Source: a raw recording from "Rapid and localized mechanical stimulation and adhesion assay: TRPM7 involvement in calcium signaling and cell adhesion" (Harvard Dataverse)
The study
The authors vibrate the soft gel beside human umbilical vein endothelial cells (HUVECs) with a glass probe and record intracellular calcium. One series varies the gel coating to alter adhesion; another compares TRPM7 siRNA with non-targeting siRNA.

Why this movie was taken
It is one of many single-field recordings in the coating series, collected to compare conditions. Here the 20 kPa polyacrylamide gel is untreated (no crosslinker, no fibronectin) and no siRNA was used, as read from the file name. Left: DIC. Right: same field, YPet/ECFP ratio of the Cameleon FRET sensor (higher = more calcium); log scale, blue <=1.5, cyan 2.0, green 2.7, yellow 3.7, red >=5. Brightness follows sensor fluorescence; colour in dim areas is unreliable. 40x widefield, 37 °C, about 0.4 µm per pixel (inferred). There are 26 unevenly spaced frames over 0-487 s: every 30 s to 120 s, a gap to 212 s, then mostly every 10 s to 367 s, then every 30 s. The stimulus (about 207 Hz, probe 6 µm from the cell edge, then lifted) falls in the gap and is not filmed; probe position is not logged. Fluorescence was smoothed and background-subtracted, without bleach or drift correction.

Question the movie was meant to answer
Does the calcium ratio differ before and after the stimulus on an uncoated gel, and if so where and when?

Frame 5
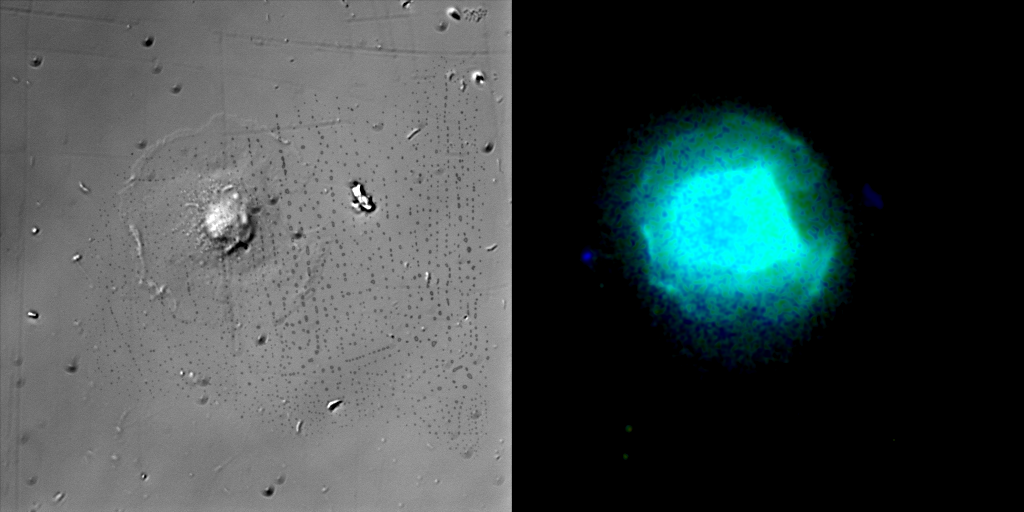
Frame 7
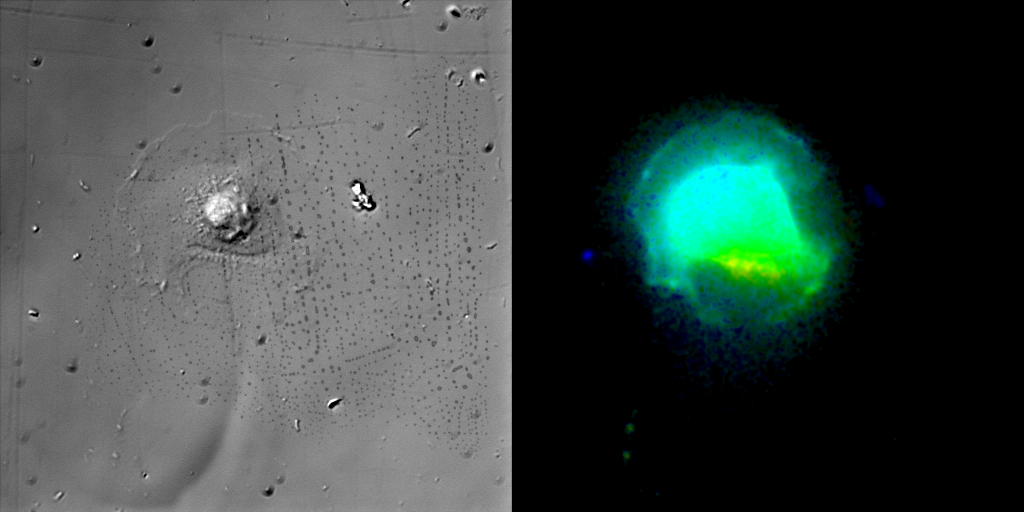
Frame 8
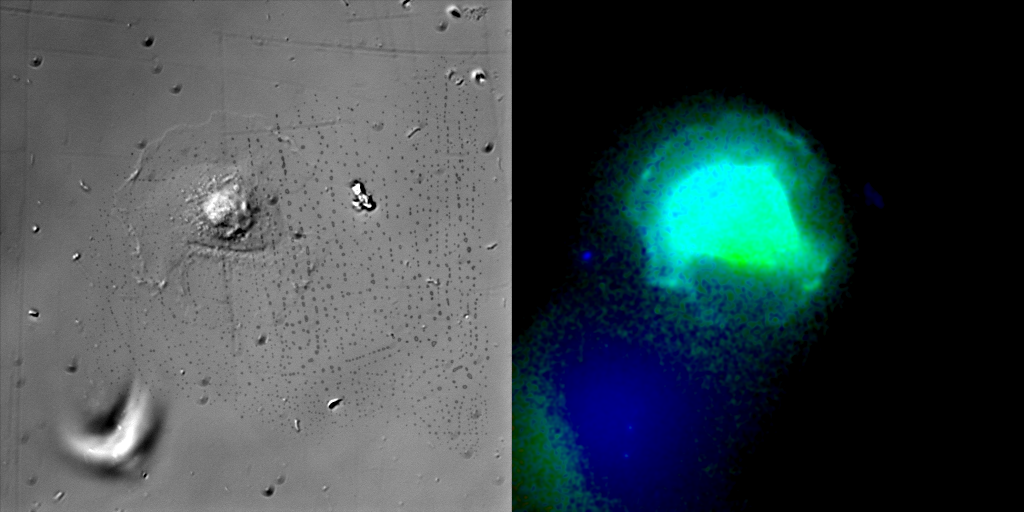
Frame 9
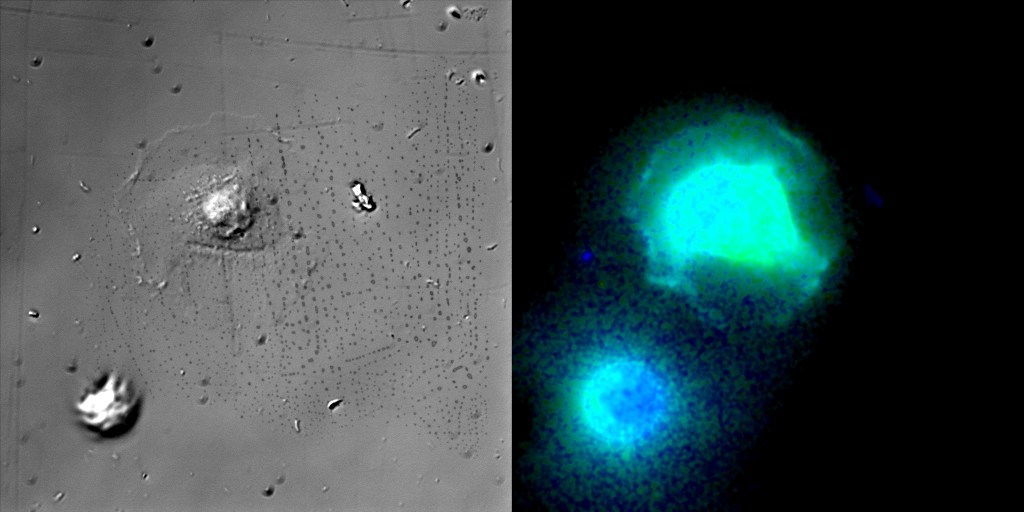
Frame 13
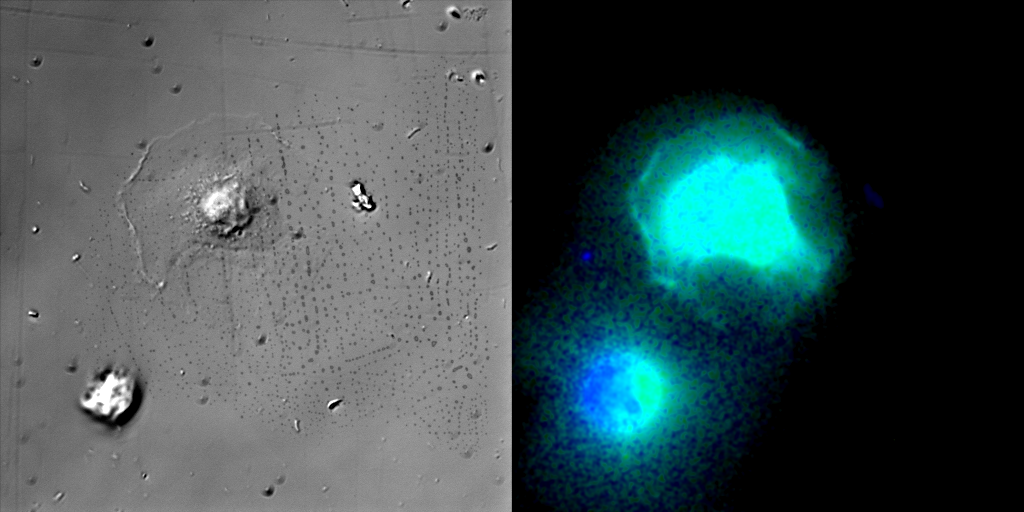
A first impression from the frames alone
Steep calcium rise fades in place without becoming a filmed whole-cell wave. Seen: in the first two frames after the gap the flank band reads about 3.4 then 3.3, while the far side reads about 2.1. The band then fades to near the body level by frame 10. Known: calcium entering an endothelial cell often recruits store release and spreads. Inference: entry here was either too small or too brief to trigger regenerative release, or a whole-cell phase ended in the unfilmed gap. It remains open whether channels or a resealing tear admitted the calcium.

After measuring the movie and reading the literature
Local calcium rise near probe, already described
After the gel beside it was shaken, this one blood-vessel cell raised calcium mainly along one flank for about half a minute, a local type of response that the same laboratory had already described.

What could not be tested comes first: no movie here has a calcium chelator, channel blocker, store inhibitor or membrane dye, and the stimulus itself was not filmed. The cause of this calcium rise is therefore inferred.

What is seen is one cell and one stimulus. Before vibration the ratio was even, about 2.0. Afterwards one flank stood at 3.06, then 3.00, 2.35, 2.15 and 2.05 by 247 s. In thirds of the cell, the near third rose 21.8% and the far third 2.4%. Drift, focus and baseline noise do not explain it. 'In place' needs care: the raised area grew between the first two frames, but the cell edge was also moving, and only about 3 um of the advance exceeds that movement. A new fold borders the band, and the flank dims for good.

Some measurements go against a simple reading. In the band, reconstructed YPet did not rise, although ECFP fell; the right lobe behaved as expected. This comes from display brightness under an assumption, in a flank that was thinning. The far side rose slightly above its own noise. The ratio picture is widefield, smoothed and saturated in the body, so it could hide a weak spread or leakage; it is less likely to create a broad rise lasting two frames that then disappears while the fold remains.

Clear local responses occur in 3 of 6 movies, including one on a fully coated gel; one shows a trace, one a small uniform shift, and one, on low fibronectin, a strong whole-cell response. The last shows that the measurement detects a global response; it stayed raised for more than 100 s. This makes a completed wave in the gap unlikely here, but it is a single example. These counts do not support weak adhesion as the reason for locality.

The type of response is known. The source paper calls a transient rise near the probe, weaker farther away, the usual response, and reports weaker responses on uncoated gels. The nearest paper, from the same laboratory in 2011, counted 80% global and 20% local responses and found that blocking PLC, emptying stores or inhibiting myosin left mostly local ones.

The best explanation is that known local response: entry at the strained flank with too little store release to spread. A small resealing tear remains the main rival and is untested. Nothing beyond the link to a fold in one cell is left as new, so interest is low.

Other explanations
(1) Resealing membrane tear or direct probe contact at the flank, about 22%. For: new fold, lasting brightness loss at the flank, highest ratio beside the fold. Against: cell stays attached and the ratio recovers. Untested: body is display-saturated and no impermeant dye was used, so leakage cannot be judged. (2) Whole-cell wave that ended in the unfilmed gap, about 5%. Against: the paper says imaging resumed immediately after triggering and lifting; the only global response opened (1 of 6 movies) took more than 100 s to decay, while here the far side is about 2% up with the flank still 55% up. One example cannot exclude a brief wave; the small far-side rise above noise, decaying over f6-9, is compatible with either a wave's tail or diffusion. (3) Ratio artefact from thinning or movement between channel exposures, about 8%. For: sensor brightness falls in the band and YPet does not rise there; the cell was moving. Against: 4000-6500 px raised over two frames, smooth decay, and the fold and dimming persist after the ratio has normalised.

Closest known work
PMC3203865 (opened) is nearest: same laboratory, HUVECs, Cameleon, gel vibration; global responses in 80% and local in 20% of samples, the local ones with little or no distal rise, plus the drug tests. Differs: fibronectin-coated gel, horizontal vibration, probe 13 um away and 25 um deep. PMC4422584 (opened): the source; same device and gels, calls the local transient typical. PMC10161044 (opened): HUVEC wound repair; bears only on the tear rival. PMC4337650 (abstract only): laser-tweezer force in stem cells, membrane entry versus ER release. Left as new: only the detail that this local rise borders a fresh fold in one uncoated cell; no new principle.

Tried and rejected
Stage drift, focus and pre-stimulus noise as causes: rejected. Strict 'in place': partly rejected; the expansion exceeds cell movement by only 7-8 px. My earlier statements corrected: contour range is 3-27 px, peak shift 1-9 px, and part of both is movement. Weak attachment as the reason for locality: dropped, because the fully coated cell was also local. Channel recovery from display brightness: ambiguous. Coating trend and store dependence: not testable with six movies and no drugs. In 04-27 C1 a small patch at the cell margin reaches a log change of 0.255, but the median around it is +1%, so it was not counted.

